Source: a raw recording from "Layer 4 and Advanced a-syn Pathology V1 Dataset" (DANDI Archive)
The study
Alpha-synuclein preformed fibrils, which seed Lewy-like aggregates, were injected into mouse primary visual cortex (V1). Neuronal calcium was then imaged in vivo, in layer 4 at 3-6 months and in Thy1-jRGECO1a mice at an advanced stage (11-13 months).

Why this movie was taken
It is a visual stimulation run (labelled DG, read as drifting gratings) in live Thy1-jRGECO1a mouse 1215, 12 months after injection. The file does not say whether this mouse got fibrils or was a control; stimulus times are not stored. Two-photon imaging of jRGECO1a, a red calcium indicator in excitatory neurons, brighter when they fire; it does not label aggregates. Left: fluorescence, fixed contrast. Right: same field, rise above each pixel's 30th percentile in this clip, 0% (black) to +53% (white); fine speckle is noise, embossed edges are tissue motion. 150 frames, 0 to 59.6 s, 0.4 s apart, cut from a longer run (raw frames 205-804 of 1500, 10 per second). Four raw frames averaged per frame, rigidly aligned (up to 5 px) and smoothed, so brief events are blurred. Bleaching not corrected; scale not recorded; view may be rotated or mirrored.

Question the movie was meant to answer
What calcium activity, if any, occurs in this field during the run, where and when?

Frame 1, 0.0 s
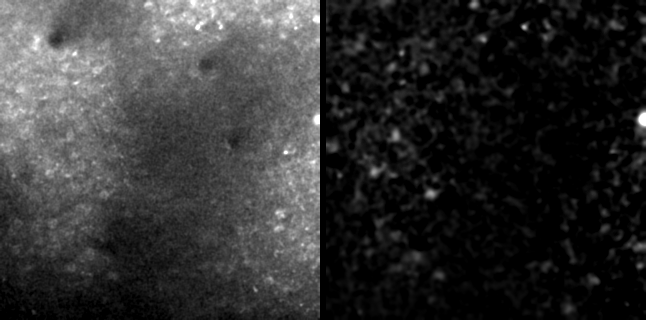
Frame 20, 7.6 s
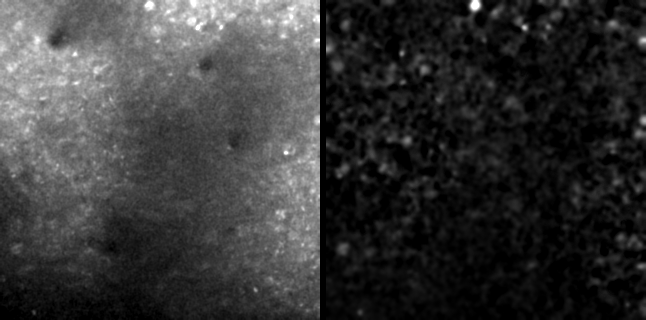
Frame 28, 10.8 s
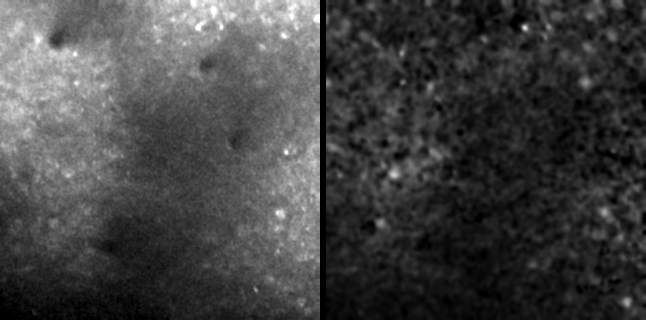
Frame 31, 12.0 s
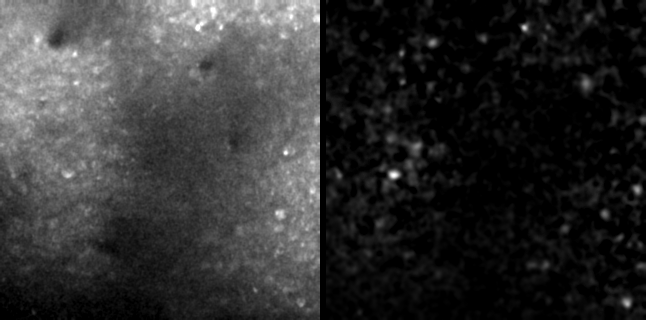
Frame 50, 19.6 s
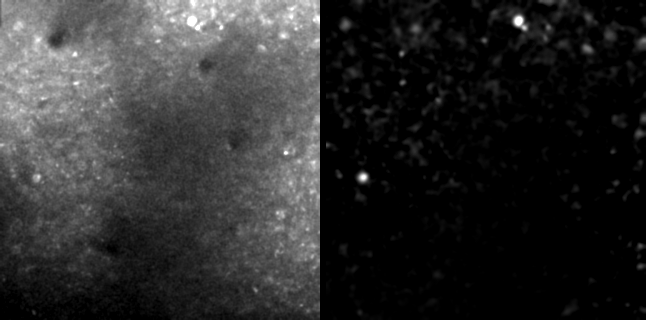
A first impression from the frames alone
Neurons hold different phases of one 4 s cycle. Seen: right-edge events from 3.6 s on fall near one phase, close to the diffuse peaks. Most events of the soma beside the lower vessel (4.8, 8.4, 24.0, 28.8, 36.8, 48.0 and 52.4 s) come about 0.5-1.5 s later, near the diffuse troughs; 41.6 and 54.4 s are exceptions. Known: V1 contains ON, OFF and sustained responses. Inference: the second cell may respond to grating offset or the blank, or be released from inhibition when drive ends. The troughs also lower the surrounding haze, which makes a soma stand out and could bias its apparent phase.

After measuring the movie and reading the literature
One late-firing visual neuron in a four-second rhythm
During a visual display, one nerve cell at the image edge in a mouse's visual cortex brightens at nearly the same moment of each four-second cycle, and one other cell tends, less reliably, to brighten about 1.2 seconds later, for reasons this recording cannot show.

What limits this finding comes first. Stimulus times are not stored, so the decisive test, aligning events to grating and blank, cannot be run. The claim of neurons at different phases rests, in this movie, on two hand-picked cells; a strict automatic test found 0 of 46 other spots firing out of step with their surroundings.

The rhythm itself is solid. Cell signals peak at 0.25 Hz in four of four grating movies from three mice and not in the one spontaneous movie, which covers this same field. In raw traces, 20 of 46 spots are locked here, against 0 of 42 in the spontaneous run. Visual drive is the natural inference.

The right-edge neuron follows it cleanly, with 13 peaks at about 3.4 s modulo 4 (R=0.95). It is cropped by the image border, but strips across it agree.

The soma beside the lower vessel makes larger, less regular transients. Its mean phase is near 0.95 s, or 1.2 s after the edge cell once neuropil is corrected (95% interval 0.94-1.60 s). The reader's proposed refutation, that correction would remove the gap, did not occur: the phase holds for local-ring coefficients from 0 to 0.7. Yet locking is weak: p=0.05 raw and 0.004 as a ratio, its strongest period is about 6.5 s, and R falls from 0.87 to 0.55 when the reader's two exceptions are counted. Uncorrected, the lag interval is unconstrained. Omitting 20-28 s, when tissue or focus moved, gives p=0.0006 at the same phase, but that choice was post hoc. Haze was not low at its events, so 'near the troughs' is true only of average phase.

Haze is a genuine trap: ratio correction made 8.7% of random spots look locked. It also produced an apparent second cell group in three other movies. Requiring raw and corrected agreement, >1 s from the local ring, leaves 0 of 43, 2 of 51 and 1 of 51 spots. That test is insensitive, because raw traces carry in-phase haze, but the general two-group claim is not supported.

Averaging and smoothing limit timing to about 0.4 s but do not create the rhythm, which the spontaneous clip lacks. Fifteen cycles are few, so the excerpt could have made one cell look locked. Indicator half-decay of 110-180 ms is too short to explain a 1.2 s lag.

Offset response, blank response and release from inhibition are all untested. ON and OFF neurons in mouse V1 are established and delayed reactivation after brief gratings is published. The record does not mention timing and no associated paper was found. Injection status is unknown, so nothing here bears on fibrils.

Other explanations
1. The vessel soma is not truly 4 s locked; irregular firing plus picking by eye: about 30%. For: p about 0.05 raw over the full clip, a stronger 6.5 s peak, R 0.87 to 0.55 with exceptions. Against: same phase in both halves, and p=0.0006 raw without the disturbed 20-28 s (post hoc).
2. Haze or neuropil subtraction: about 10% for this soma. For: 8.7% of 149 random spots look locked in ratio traces, 5 at the late phase; most other ratio-late spots here vanish in raw (9 to 2; none pass the strict test). Against: 0 of 149 random spots are late-locked raw at p<0.05, and this soma's raw phase is 0.98 s.
3. Both cells respond within the grating, to different directions, drift phases or a static/moving segment: about 20%, one reading of the 60% above; not separable without stimulus times.
4. Delayed reactivation or post-inhibitory rebound: about 10%, also within the 60%; untestable here.
5. Indicator decay: <5%. Half-decay in these mouse lines is 110-180 ms.
6. Tissue motion, focus or hemodynamics: <5% for most events (<=0.4 px; largest events about 80% against 10% in the ring); the 22.4-24.0 s events are unsafe.
7. Fibril pathology: no evidence; injection status unknown.

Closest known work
Nearest: PMC9072422 (passages opened): mouse V1 contains ON and OFF neurons, arranged in domains. Same: V1 cells prefer opposite transitions. Differs: ON/OFF mapping, no 4 s grating trials, no fibril model. Left as new: nothing general; only one weakly timed cell in this dataset.
PMC4537103 (passages opened): late V1 reactivation hundreds of ms after a grating flash, lasting about 2 s; mentions the 'well-known OFF response'. Differs: 50 ms flash; late activity not evident for flashes over 200 ms.
PMC6181368 (passages opened): Thy1-jRGECO1a V1 responses to 1 Hz gratings, fast decay; no phase comparison in the passages read.
PMC5519560 (abstract a check, one passage): grating-driven V1 neuropil is strong, and a high correction factor gives prolonged, non-physiological response-peak delays; relevant to rival 2.
PMC8643497 (only reference-list matches seen). PMC7092962 and PMC7237886: searched for offset terms, nothing relevant seen.

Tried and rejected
In-plane drift: rejected (<=0.4 px). Repeated frames: rejected. Edge cropping as the cause of the edge cell's rhythm: not supported (three strips agree). Neuropil subtraction as the cause of the vessel-soma phase: not supported for that cell, accepted for many others. My own claim of two cell groups in three other movies: its windows were chosen after seeing the histograms, and the strict test reduced it to 0/43, 2/51 and 1/51, so it is withdrawn as a general statement. The strict test is hard on antiphase cells because raw traces carry in-phase haze, and it too did not pick the vessel soma, so a zero is not proof of absence. Coefficient-1.0 and global-ring values of 2.93-2.95 s are probably sign inversions from a negative baseline and were set aside (inference). A shared phase clock across recordings was tried; neuropil phases and this run did not align, so no onset was inferred. Processing: averaging four raw frames plus 1-2-1 smoothing limits timing to about 0.4 s and blurs brief events but cannot by itself make a 4 s rhythm, which the identically processed spontaneous clip lacks. The clip is 15 cycles of a longer run, so chance locking of one cell by excerpting is possible.

